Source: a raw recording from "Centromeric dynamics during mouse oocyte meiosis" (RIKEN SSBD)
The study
Confocal time-lapses of mouse oocytes in meiosis, on SUMO, PIAS ligases, Sgo2 and PP2A at centromeres, and on centromeric cohesion.

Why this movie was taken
It is one of several raw recordings of oocytes expressing a dominant-negative PIAS fused to CENP-C, which tethers it to kinetochores. Here the linker is, by its name, a cleavable Rec8 fragment; sister recordings use a non-cleavable one. Rec8 is the meiotic cohesin subunit cut by separase, so the pair presumably compares a releasable with a permanent tether. Left panel: fluorescence, a maximum projection of 10 planes 2.6 µm apart; green is mNeonGreen on the fusion, magenta is H2B-mCherry (chromosomes). Right panel: transmitted light, middle plane only. The field is 30 µm, at 0.119 µm per pixel. There are 147 frames about 6.02 min apart, 0 to 879 min; the stage at the first frame is not recorded. Seven frames are missing and black. Images are smoothed, with gamma 0.8 and fixed contrast per channel, so a weak channel may show mostly background. Bleaching is uncorrected. Whole-field jumps are probably the microscope re-centring, and the small field may not always contain the chromosomes. The recording was not chosen for what it shows and may be uneventful.

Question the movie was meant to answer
Where is the tethered fusion over time, if detectable, and how do the chromosomes behave in its presence?

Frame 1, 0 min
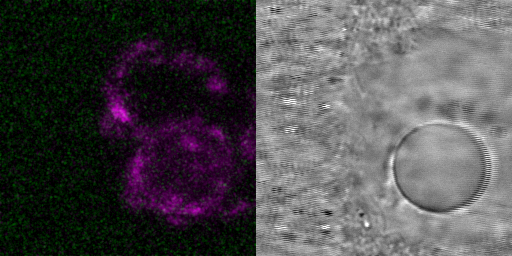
This is a fully grown or nearly grown mouse oocyte still arrested in prophase I, with its large nucleus (the germinal vesicle) intact. The smooth nucleoplasm lies beside granular cytoplasm and holds a sharply outlined sphere about 11 µm across, the compact nucleolus typical of this stage. H2B-mCherry shows chromatin wrapped around that nucleolus, with brighter clumps that are probably heterochromatin, and a second arc of chromatin looping through the nucleoplasm, perhaps along the nuclear envelope or around another body outside the transmitted-light plane. No individual condensed bivalents are resolved.

On resumption of meiosis, CDK1 normally drives envelope breakdown and condensation, and a spindle then aligns the bivalents. At anaphase I, separase cleaves Rec8 along the arms so homologues part, while Sgo2-PP2A protects centromeric Rec8 and keeps sisters paired until meiosis II. Here a dominant-negative PIAS is tethered to kinetochores through CENP-C, presumably to disturb SUMO ligase activity there. The Rec8-derived linker should let separase release it, although it might not be cut efficiently.

The mNeonGreen fusion shows no centromeric foci above noise. Its weak signal is clearly lower, roughly half as strong, within the nucleus than in the cytoplasm, so the fusion is probably kept out of the nucleus, although cytoplasmic autofluorescence could contribute.

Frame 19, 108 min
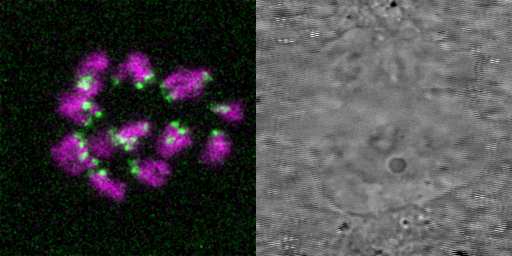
The oocyte has resumed meiosis. The nucleus keeps its outline through 84 min, but by then the nucleolus has already shrunk and roughened and the H2B-mCherry chromatin is gathering into denser masses; by 90 min the outline has gone and the chromatin forms bright clumps. Only a round body about 2 µm across, probably a nucleolar remnant, remains. By 108 min the clumps have resolved into separate stout bodies, mostly bivalents. About a dozen can be distinguished, fewer than the 20 expected, so some probably overlap or lie outside the imaged volume. A smooth, organelle-poor area still marks the former nucleus. This abrupt switch fits CDK1 activation, which dissolves the envelope and drives condensation.

The mNeonGreen fusion is absent from chromosomes at 84 min, barely discernible at 90 min and already forms bright foci at 96 min, at chromosome ends where mouse telocentric centromeres should lie. So rapid a gain fits a cytoplasmic pool reaching the centromeres once the envelope opens, though new synthesis or cell-cycle-regulated CENP-C binding could contribute. Several foci face the centre of the loose chromosome ring, as expected if kinetochores are engaging an early microtubule mass, which is unlabelled here.

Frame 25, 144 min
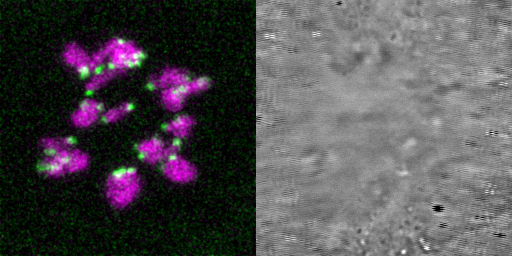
The oocyte is in early prometaphase I, with chromosomes reshuffling but no metaphase plate forming. The H2B-mCherry bodies stay in a loose ring about 20 µm across while neighbours shift and gather into fewer clumps. Two bodies that lay side by side at 126 min appear as one from 132 min, most likely by overlap in projection. Many centromeres still face the ring's interior, which supports the earlier idea of attachment to a central microtubule mass.

Between 126 and 144 min, chromatin near the middle draws out until a slim rod about 3.5 µm long lies there with a focus at each end. This is the arrangement expected of a bivalent whose homologous centromeres are pulled apart, although tilting could contribute to its narrow look. Most others show no such opposition, so stable bi-orientation is probably still rare.

The fusion remains concentrated at centromeres without obvious loss, as expected before separase activation; this cannot yet test whether the linker is cleavable. The former nuclear area has lost its clear border, suggesting cytoplasmic mixing.

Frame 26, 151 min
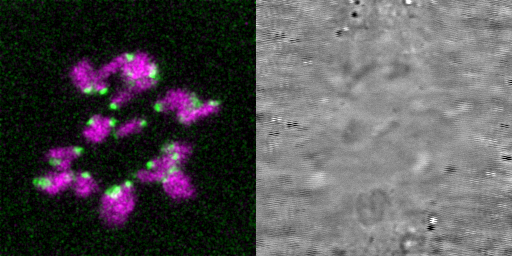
The oocyte stays in early prometaphase I, its bivalents still being pulled about without aligning. Beyond a shift shared by the whole set, which may be stage movement, the upper chromosomes slip about 2 µm past the lower ones in one interval. Uneven microtubule forces, or tilting of the whole set, could explain this. On one side of the ring a clump loosens into three distinguishable H2B-mCherry bodies, while opposite it neighbouring bodies close up. The clumps are therefore temporary, formed by crowding or overlap, not by fusion.

The slim central rod keeps its length and its opposed centromeres through a second frame, strengthening the case for a bi-oriented bivalent. One focus is now fainter and seems to sit just off the chromatin, perhaps because it is tilted or pulled outward. Most other bivalents show no such stretch.

The fusion remains at centromeres; regrouping of foci reflects chromosome movement, with no sign of general release.

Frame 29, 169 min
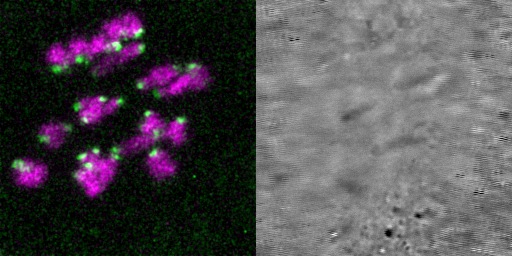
The oocyte is moving toward bipolar organisation in prometaphase I, as more bivalents come under opposed pulling along a shared direction. On one side of the ring, tangled H2B-mCherry bodies at 151 min resolve by 163 min into two nearly parallel rods with foci toward opposite ends. A bridge near the lower cluster likewise draws out into a rod about 5 µm long with foci at both ends. These rods run roughly parallel, and the uppermost bodies have lined up along the same direction by 169 min. The simplest explanation is that the unlabelled microtubule mass is elongating into a spindle along this axis, though overlap exaggerates some lengths.

Alignment lags behind stretching. Bivalents still lie scattered along the axis, and rounder ones with clustered foci are probably unstretched or seen end-on. The earlier central rod overlaps its rounder neighbour from 163 min and can no longer be followed separately.

The fusion stays at centromeres, giving no sign of separase-dependent release.

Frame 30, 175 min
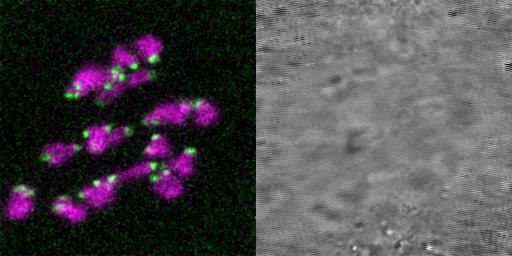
The oocyte continues through prometaphase I, with opposed pulling spreading unevenly and no metaphase plate yet. Allowing for a displacement of about 3 µm shared by most chromosomes, probably stage or whole-spindle movement, the rods keep their common direction. The slim bivalent beneath the upper group now has a fusion focus visible near each end, and a smaller body on the left has drawn out slightly along the same direction between opposed foci. Both suggest bi-orientation.

Peripheral bivalents behave differently. The upper row and the large lower clump loosen into separate H2B-mCherry bodies, several with all their visible centromeres facing inward, probably lying against the surface of the unlabelled microtubule mass without opposed tension. In mouse oocytes, such peripheral placement often precedes alignment. The two parallel rods on the right now overlap almost end to end, so their arrangement was not stable.

The fusion remains centromeric, with no general release.

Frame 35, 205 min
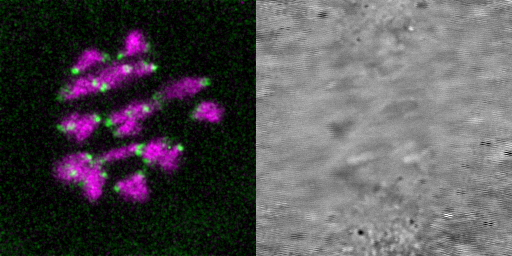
The oocyte is in mid-prometaphase I, with its bivalents starting to gather along the presumed spindle axis while more come under opposed pulling. Measured along that axis, the H2B-mCherry set shortens from about 25 to 20 µm, mainly because the outlying body at lower left moves roughly 5 µm inward relative to the rest after 187 min and joins its neighbours by 199 min. This looks like congression, probably driven by kinetochore attachments and motors along microtubules.

Bi-orientation also spreads to the periphery. The topmost body, with its centromeres clustered on its inner side at 175 min, shows foci at two corners by 187 min and still on opposite flanks at 205 min; its neighbour also has opposed foci. The small bivalent on the right still faces inward, apparently without such opposition. The bivalents lie in parallel files along the axis, briefly almost end to end in the middle file, so no metaphase plate exists yet.

The fusion stays centromeric, as expected before separase activation.

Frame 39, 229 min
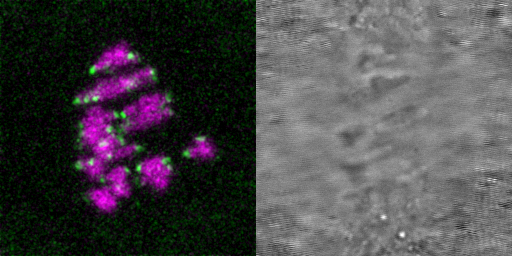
The oocyte is in mid-prometaphase I, gathering its bivalents toward the spindle's middle without yet forming a plate. Leaving aside one outlier, the H2B-mCherry set narrows from about 18 to 12 µm along the presumed spindle axis while staying roughly 20 µm across it, as expected of congression. The right-hand rod, almost end to end with its file neighbour at 205 min, overlaps it by 217 min, still reaches outward at 223 min, and by 229 min lies in a compact block with centromeres on both flanks. This uneven progress suggests shifting kinetochore and motor forces, although projection hides depth.

The two uppermost bodies draw together, with foci remaining at opposite ends. The small outlier slips about 2 µm across the axis relative to its lower neighbour but does not join the group; its two visible foci, inward and upward, do not show clear bi-orientation.

The fusion remains centromeric, with no sign of general release.

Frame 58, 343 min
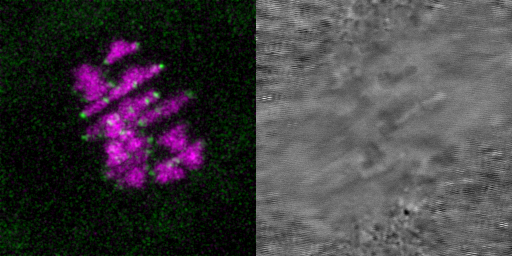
The oocyte remains in prometaphase I: most bivalents are under opposed pulling, but they do not settle into a tight plate. The compaction seen at 229 min does not hold. The outlier rejoins the right side by about 247 min, yet the set spreads to roughly 18 µm along the axis through 307 min, then tightens to about 12-14 µm by 331-343 min. Another slim body protrudes at lower left at 265-289 min, and a rounded one sits apart on the left at 307-325 min. Such exchanges suggest attachments being made, lost or rebalanced, probably with ongoing error correction.

The spindle itself seems bipolar: rods stay parallel within a smooth, streaked, organelle-poor zone, and their axis tilts by roughly 10° by 343 min. The longest rod, about 11 µm with intermediate foci, is probably two or more bivalents nearly end to end.

The fusion remains centromeric, but its foci are about 30% dimmer than at 229 min while H2B-mCherry holds steady. Foci fade similarly in sister recordings with the non-cleavable linker, so bleaching or turnover explains this better than cleavage. Whether the tethered fusion impairs alignment needs a control without it.

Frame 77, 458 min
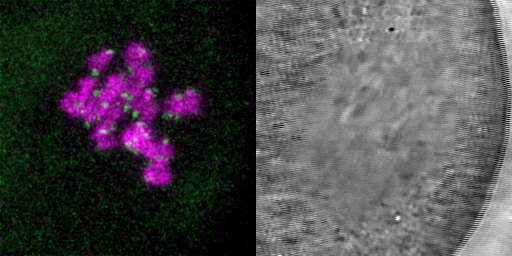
The oocyte is still in prometaphase I about 6 hours after envelope breakdown, and its whole chromosome set turns while several bivalents stay outside the main group. At 361-379 min, slim bivalents lie parallel with centromeres at opposite ends. Around 397 min many look shorter and rounder, but parallel rods with foci toward their ends are clear again at 421-445 min, so opposed pulling was not lost for long and the rounding was probably partly tilt or overlap.

Between 421 and 433 min the rods and the outlying bodies turn together by roughly 25-30°, leaving the rods more nearly parallel with the cortex that has come into view. The simplest explanation is that the spindle rotated in the plane of view. At 458 min the rods are less well ordered and one body remains apart on the right. A rounded left-hand body with foci mainly on its inner side at 361-379 min stays apart for over an hour, so it is probably not stably bi-oriented. The set stays roughly 13-14 µm from the cortex, so migration is not shown.

The fusion remains centromeric though faint, and no homologues separate, as expected if separase is inactive.

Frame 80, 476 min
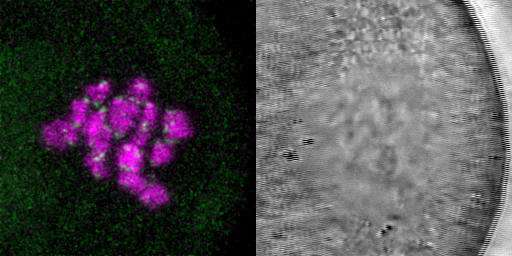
The oocyte remains in prometaphase I, still exchanging chromosomes around a spindle that can pull on bivalents but does not gather them into a plate. At 464 min several slim H2B-mCherry rods lie parallel, some with foci near opposite ends, so the rounding seen earlier was probably at least partly tilt in projection, not lasting loss of tension. By 476 min these rods have swung closer to parallel with the nearby cortex, and the streaks in the organelle-poor zone have blurred. The outer bodies keep nearly the same layout, so the rods probably pivoted or tilted within the set; simple in-plane rotation of the whole spindle fits less well.

The edge loosens meanwhile. A rounded body on the left becomes distinct, and a smaller one leaves the lower clump by 470 min. This looks like a neighbour separating, not anaphase, because the rest of the set shows no coordinated parting. Weak attachment could explain both.

The fusion remains faintly centromeric, with no general release.

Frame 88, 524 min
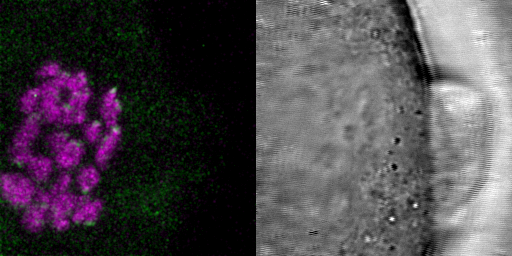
The oocyte first restores parallel bipolar pulling, then enters anaphase I. From 482 to 518 min slim bivalents lie in parallel files roughly along the nearby cortex, several with opposed centromeres, while rounded bodies stay at both sides and no tight plate forms.

By 524 min, about 7.2 hours after envelope breakdown, the H2B-mCherry set has lengthened along that axis from about 13 to at least 19 µm and narrowed across it from about 16 to 12 µm. It also breaks up into more and smaller bodies, looser clusters gather toward its two ends, and some bodies still lie between. Two slim rods nearest the cortex each show a focus mainly at one end, as separated homologues should. Together these point to separase having opened arm cohesion, although no reporter shows separase itself. The cortex alongside is flattened, and a cell-like protrusion without detectable chromatin adjoins it. It is unlikely to be a finished polar body, since the chromosomes have only begun to part, and this stretch was outside the earlier field.

The fusion persists at many centromeres. Its foci and H2B-mCherry both dim by about a fifth from 518 min, so their ratio is unchanged and no release is shown.

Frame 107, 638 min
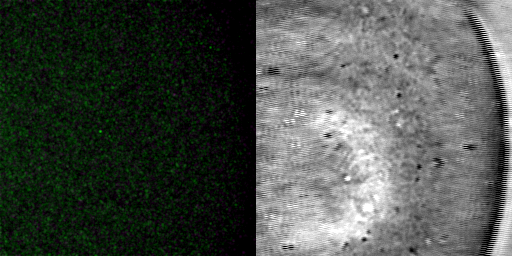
The oocyte completes anaphase I chromosome separation before its chromosomes leave the field. At 530 min the H2B-mCherry chromosomes form two distinct sets divided by a clear gap, their centres at least 15 µm apart, and each contains short rods lying roughly parallel to the line of separation. This is the homologues parting within about 12 minutes of the last intact set, at a normal-looking pace despite the loose alignment before it. No chromosome is seen left in the gap, though one set is cut by the edge of view. The cortex beside the gap is indented, probably a cytokinetic furrow.

At 536 min one set remains in view, at 542 min only a sliver at the edge, and from 548 min none. The set slides out sideways, so this is loss of view, not decondensation. A pale cytoplasmic region appears beside the set at 536 min and is still present at 638 min; an out-of-focus polar body or furrow could cause it. The later cortex is smooth, but is only one stretch.

Weak mNeonGreen foci are still visible on the separated set at 530 and 536 min. Relative to H2B-mCherry they fall by about 40% in 12 minutes, but comparable falls occur with the non-cleavable linker, so separase-dependent release is not shown.

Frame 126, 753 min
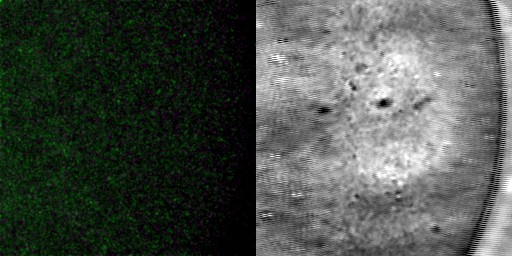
The oocyte keeps a living, moving cytoplasm, but what follows its anaphase I stays hidden because no H2B-mCherry chromatin returns to the imaged volume. Nearly four hours after homologues parted, a mouse oocyte would normally have a polar body and a meiosis II spindle. Here the visible cortex stays smoothly curved, without a furrow or protrusion, which speaks only for this stretch.

Inside, a pale, rounded cytoplasmic area is clearest at 674-698 min, loses its outline by 716-735 min and is distinct again at 753 min. It is unlikely to be a chromosome-bearing spindle or nucleus, since the projection around this plane contains no chromatin. More probably, shifting organelles or an out-of-focus structure, perhaps a polar body above or below the imaged planes, make it appear and fade, as the granules are also rearranged between frames; cell movement or refocusing may contribute.

The weak mNeonGreen signal falls off toward and beyond the cortex, even as the cortex shifts, so part of it probably comes from the cytoplasm, as unbound fusion or autofluorescence. It says nothing about linker cleavage.

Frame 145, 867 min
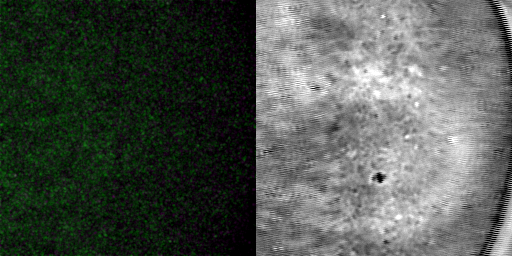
The oocyte stays intact with a mobile cytoplasm about 13 hours after envelope breakdown, but no H2B-mCherry chromatin returns, so whether it has extruded a polar body and reached metaphase II after its anaphase I remains unknown. Dark granules appear, pair up or form a short chain, then vanish between frames. They are probably organelles or inclusions carried through the focal plane by cytoplasmic flow, though slow turning of the cell or drift could also do this.

The pale area also persists while changing form. It is a compact patch until about 807 min, a pale rim around a darker granular core at 831-849 min, and a broad, weak arc by 867 min. Its outer side often curves roughly parallel to the cortex, beyond which the cytoplasm looks smoother. This fits shifting organelle zones or an out-of-focus structure better than a spindle.

The visible cortex shows no furrow or protrusion. No centromeric mNeonGreen foci can be assessed, since no chromosomes are in view.

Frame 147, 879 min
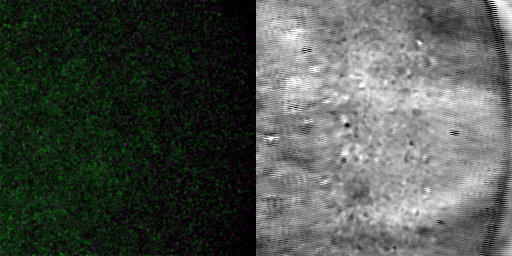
The oocyte ends the recording intact, its cytoplasm still rearranging, but with the outcome of its division unseen. The large dark granule present at 867 min is gone from its place by 873 min and smaller ones appear elsewhere, while a diffuse dark patch stays recognisable from 873 to 879 min but shifts about 2 µm away from the cortex. Small inclusions are therefore probably carried through the focal plane faster than broader organelle zones reorganise.

The pale arc moves outward until it nearly meets the cortex, leaving darker cytoplasm mainly to either side. The cortex shifts by no more than about 1 µm, too little to explain this alone. Redistribution of organelles is likely, but cell turning or refocusing could contribute. With no H2B-mCherry chromatin there, it gives no evidence of a spindle approaching the cortex, and this stretch shows no furrow.

The fusion was thus followed at centromeres through prometaphase I with unstable alignment and onto the separating chromosomes of anaphase I. Polar-body extrusion, meiosis II and the fusion's later fate were not seen, and whether it caused the loose alignment remains untested here.

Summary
A mouse oocyte leaves prophase I when CDK1 drives nuclear envelope breakdown and condensation; a spindle then bi-orients and aligns the bivalents until separase cuts Rec8. Here the nucleus keeps its outline through 84 min, as the nucleolus shrinks, and has lost it by 90 min. By 108 min H2B-mCherry chromatin forms stout, mostly bivalent bodies in a loose ring, with the fusion at centromeres. From about 126-169 min slim rods with opposed centromeres appear and become parallel, implying bipolar pulling by an unlabelled spindle. Congression tightens the set by 229 min, it spreads to about 18 µm along the axis through 307 min and narrows again to 12-14 µm by 343 min. Until 518 min rods remain under opposed pulling, the whole set turns by 25-30° at 421-433 min, some bodies lie apart and no tight plate forms. At 524 min, about 7.2 hours after envelope breakdown, anaphase I begins, and at 530 min two chromosome sets lie at least 15 µm apart beside an indented cortex, probably a furrow. One set is in view at 536 min, a sliver at 542 min and none from 548 min, so polar-body extrusion and meiosis II are unseen.

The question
The movie answers much of this. The fusion is absent from centromeres through 84 min, barely discernible at 90 min, bright from 96 min and brightest at 126-169 min. It stays centromeric but fades by more than half by 518 min, and weak foci are still visible on the separated chromosomes at 530 and 536 min. In its presence, chromosomes condense, many bivalents come under bipolar tension and homologues part, although alignment stays loose and unstable for about seven hours. That time to anaphase and that spread lie within the range of the sister recordings with either linker (about 5-8 hours), so neither is peculiar to this oocyte; without a fusion-free control, neither can be attributed to the fusion. Separase-dependent release is not shown: foci weaken relative to H2B-mCherry during anaphase, but also do so with the non-cleavable linker. The missing foci at 879 min are not evidence of cleavage, since no chromosomes are in view.

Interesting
1. The fusion becomes concentrated at centromeres within about 12 min of the last intact nuclear outline, and before that its signal is about half as strong in the nucleus as in the cytoplasm. Nuclear exclusion therefore probably kept it from CENP-C sites, although binding may also be cell-cycle regulated. The timing is clear and recurs in sister oocytes; the cause is less certain. Delaying breakdown with a CDK1 inhibitor, and testing a version with a nuclear import signal, would separate access from binding.

2. Centromeric foci fade by more than half between 169 and 518 min, before anaphase, while H2B-mCherry, barely saturated in the display, holds steady. Foci fade by about 40-60% in sister recordings with both linkers, so early linker cleavage is unlikely; bleaching or turnover on CENP-C remain. FRAP, and recordings at a lower exposure rate, would tell them apart.

3. Homologues part and move at least 15 µm apart within about 12 min although the bivalents never formed a tight plate, and some fusion is still on them. Cleavage may be slow or incomplete, some fusion may be protected near centromeres as Rec8 is, or the remainder may be cut later. Confidence is low because the chromosomes leave view after 536 min. Following both sets into meiosis II in a wider field, with a separase sensor and the non-cleavable linker under identical exposure, would decide.

